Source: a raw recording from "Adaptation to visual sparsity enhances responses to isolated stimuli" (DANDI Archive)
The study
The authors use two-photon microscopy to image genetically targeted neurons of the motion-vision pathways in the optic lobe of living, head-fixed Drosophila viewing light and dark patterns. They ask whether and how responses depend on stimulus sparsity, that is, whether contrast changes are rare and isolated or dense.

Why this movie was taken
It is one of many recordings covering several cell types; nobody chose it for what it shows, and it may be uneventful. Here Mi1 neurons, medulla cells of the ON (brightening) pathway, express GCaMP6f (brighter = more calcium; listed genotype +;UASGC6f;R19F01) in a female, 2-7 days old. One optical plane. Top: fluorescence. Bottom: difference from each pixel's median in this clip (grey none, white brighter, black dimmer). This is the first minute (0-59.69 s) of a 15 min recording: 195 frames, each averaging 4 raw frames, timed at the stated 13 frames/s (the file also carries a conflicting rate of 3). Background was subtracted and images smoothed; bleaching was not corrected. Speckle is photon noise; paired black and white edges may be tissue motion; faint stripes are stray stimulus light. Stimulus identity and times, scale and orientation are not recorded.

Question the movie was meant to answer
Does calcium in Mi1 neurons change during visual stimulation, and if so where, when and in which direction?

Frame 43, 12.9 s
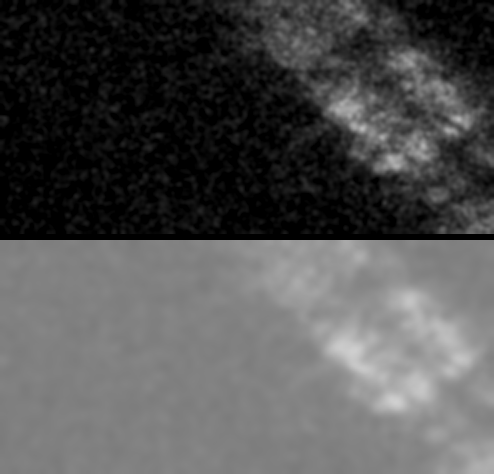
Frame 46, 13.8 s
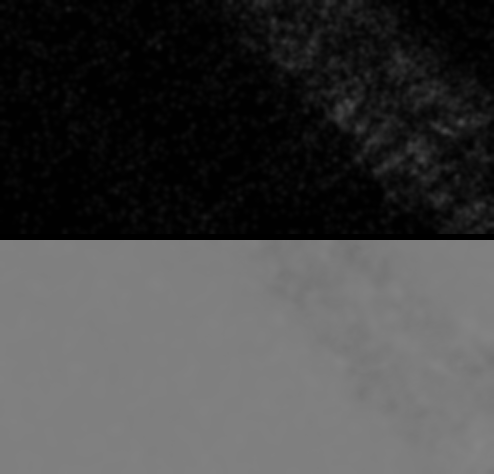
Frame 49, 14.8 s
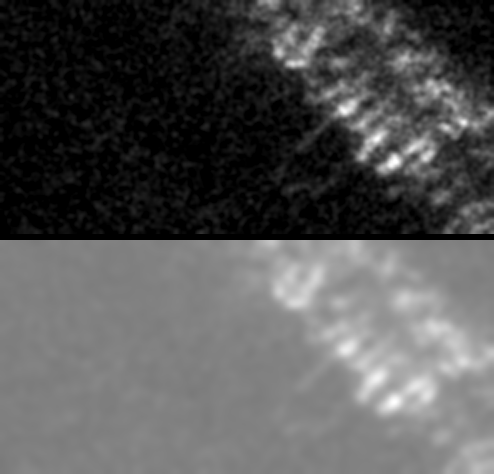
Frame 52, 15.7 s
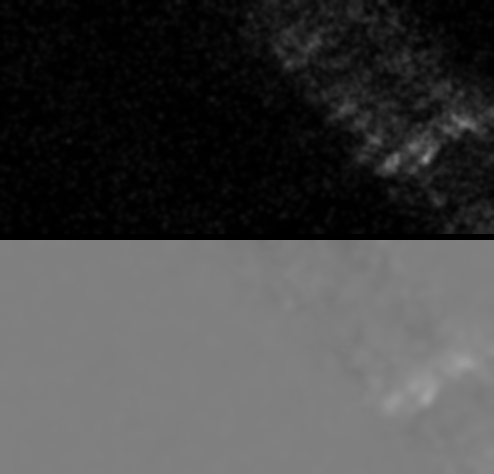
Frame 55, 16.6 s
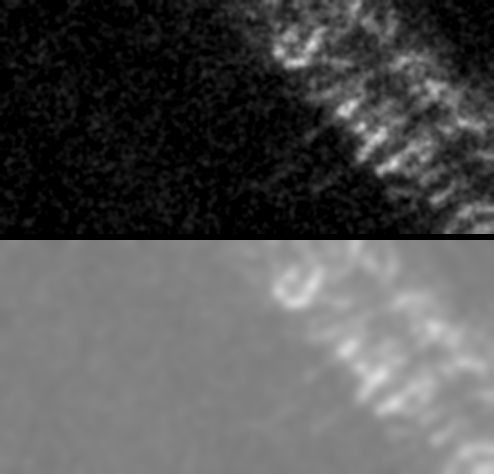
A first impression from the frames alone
Borders between active and quiet columns keep falling on the same columns, including once during a map-wide flash. Seen: the active block ends at nearly the same line of arbors at 12.9 s (just after a map-wide surge), 45.8-46.2 s and 57.8 s. At 27.4 s its fibre-side end is at the same place. At 42.5 and 47.7 s the complementary block, on the far side, starts at or within about one column of it. The columns beyond are not unresponsive, because they are strong at 24.3, 25.5, 37.2 and 54.5 s. The notes treat each border as a passing position of a moving edge. Inference: a free-moving edge should be caught at varied positions, so a fixed boundary is possible: a step in screen geometry or brightness, a stimulus bar that repeatedly stops there, an eye-region or equator boundary, or a wide-field inhibitory cell whose territory ends there. Sampling selected frames could exaggerate the coincidence, and 12.9 and 57.8 s are smeared by probable movement.

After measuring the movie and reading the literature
Activity borders repeat, but not on one line
In this fly's visual map, the line between active and quiet columns often falls at one of two places rather than at a single fixed one, probably because the moving pattern starts and stops there, although the stimulus record needed to prove that is missing.

Mi1 cells repeat once per column and map visual space, so a border between bright and quiet arbors shows where in the visual field something changed. The first reader saw borders recur on one line of columns and suspected a fixed boundary.

That single line does not hold. Measured in every frame along the fitted columns, 3 of the 6 cited borders lie near s 70 and 3 near s 24-38, about 40 px apart. The 'complementary' blocks overlap the first, and the strip between the lines responds in both. Borders do recur: 5 of 11 stimulus epochs have a step near 70, and 3 of 11 have a block starting near 26-39. The statistical support is fragile: 6 of 9 analysis settings beat uniform placement, but only 2 of 9 beat a 46 px arbor grid.

The strongest observation is dynamic. At 57-58 s a sweep of activity runs down the map and stops at s 70; columns just beyond give 4% or less of their usual response. At 46 s activity starts just before that place and spreads the other way. A Tm3 fly on a similar schedule shows a partial stop at the same frame, at its own map position and near the image margin. Schedules agree within 0.3-0.6 s, not exactly. This favours an edge start or stop position, a seam or a screen end, all options the reader listed. It is inferred: the stimulus log and receptive fields are unavailable, and the first waves of two other sweeps drive both sides of s 70. Another group attributes atypical cells to receptive fields off the screen; screens of this kind can have ends and seams.

One feature remains unexplained. Across seven map-wide flashes the fall in brightness sits at s 28-38 in the first four and at 70 in the last three, while tissue moves at most about 2 px. Retinal muscles can shift fly receptive fields, but the shift needed is large for a resting fly, the far zone changes one flash earlier than the strip, and a local gain change or occlusion would do as well. I give retinal movement 8-10%.

An inhibitory territory or equator boundary is unlikely but not excluded. Averaging of four raw frames could make a moving edge look paused, but not silence the columns beyond it. All this rests on one minute of one Mi1 fly, with partial support from one Tm3 fly. The source paper was not found. I read this as a partly correct description with a probably ordinary cause.

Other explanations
(a) Retinal or head movement shifting a screen border (about 10%, for the flash jump only). For: on s>-40, flashes 1-4 match their mean at zero shift (4 of 4, r 0.94-0.98), while flashes 5-7 match only after 30-40 px (3 of 3; r 0.83, 0.95, 0.84, against 0.4, 0.02, 0.4 unshifted), with little tissue shift. Against: the shift was chosen as the best of 81; the far zone already falls in flash 4 (0.54) before the strip rises; about 2 columns (some 10 deg, assuming 5 deg each) exceeds typical resting saccades of about 1 deg, though not the 15 deg maximum; no eye camera. The Tm3 fly changes near its stop too, in flashes 3-5.
(b) Non-uniform flashes, local gain change or an occluding leg: about 10%, untested; local gain fits the flash changes without any shift.
(c) Wide-field inhibitory territory, equator or eye-region boundary: about 5%. Against: two lines, and the strip joins either side.
(d) Arbor spacing quantising step positions, plus frame sampling: about 10% for the clustering as a whole, since only 2 of 9 settings survive a 46 px grid; it does not explain the sweep-4 stop.
(e) Tissue motion: unlikely, 0-5 px.

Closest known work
Nearest: PMC8371135 (opened, passages read): a Tm9 imaging caption attributes a few atypical cells, likely, to receptive fields outside the screen boundaries. Same: screen limits decide which cells respond. Differs: Tm9, another rig, no border on a map. PMC10522332 (opened, passages read): two-photon stimuli on three screens over 270 deg; that this dataset used such a rig is inferred. PMC10103069 (opened, passages read): retinal muscles shift receptive fields, 5.7 deg mean in one test, about 15 deg maximum; LC14 recordings, no Mi1 map. What is left as new is small: one Mi1 plane where a border takes two positions, with an unexplained change between flashes.

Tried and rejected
A single common border: rejected, 3 of 6 cited borders lie about 40 px away. Clustering as proof: rejected, because it depends on settings and on arbor spacing and appears in movies with different time courses. Tissue drift: 0-5 px. K-means independently found a strip between upper and lower territories. A check failed on an array-size error and was rerun as a check. Not run: the full 15 min, receptive-field mapping, comparison with a stimulus log, eye position. Processing: 4-frame averaging (0.31 s) hides fast travel and can make a moving edge look paused; smoothing (1 px, plus mine) blurs but should not create the sweep-4 stop; averaging along fitted column lines can shift or soften borders; scaling each position changes step sizes (hence the 9 settings); 8-bit display values clip the brightest pixels. The one-minute excerpt contains only 4 sweeps, too few to show that a border is permanent.

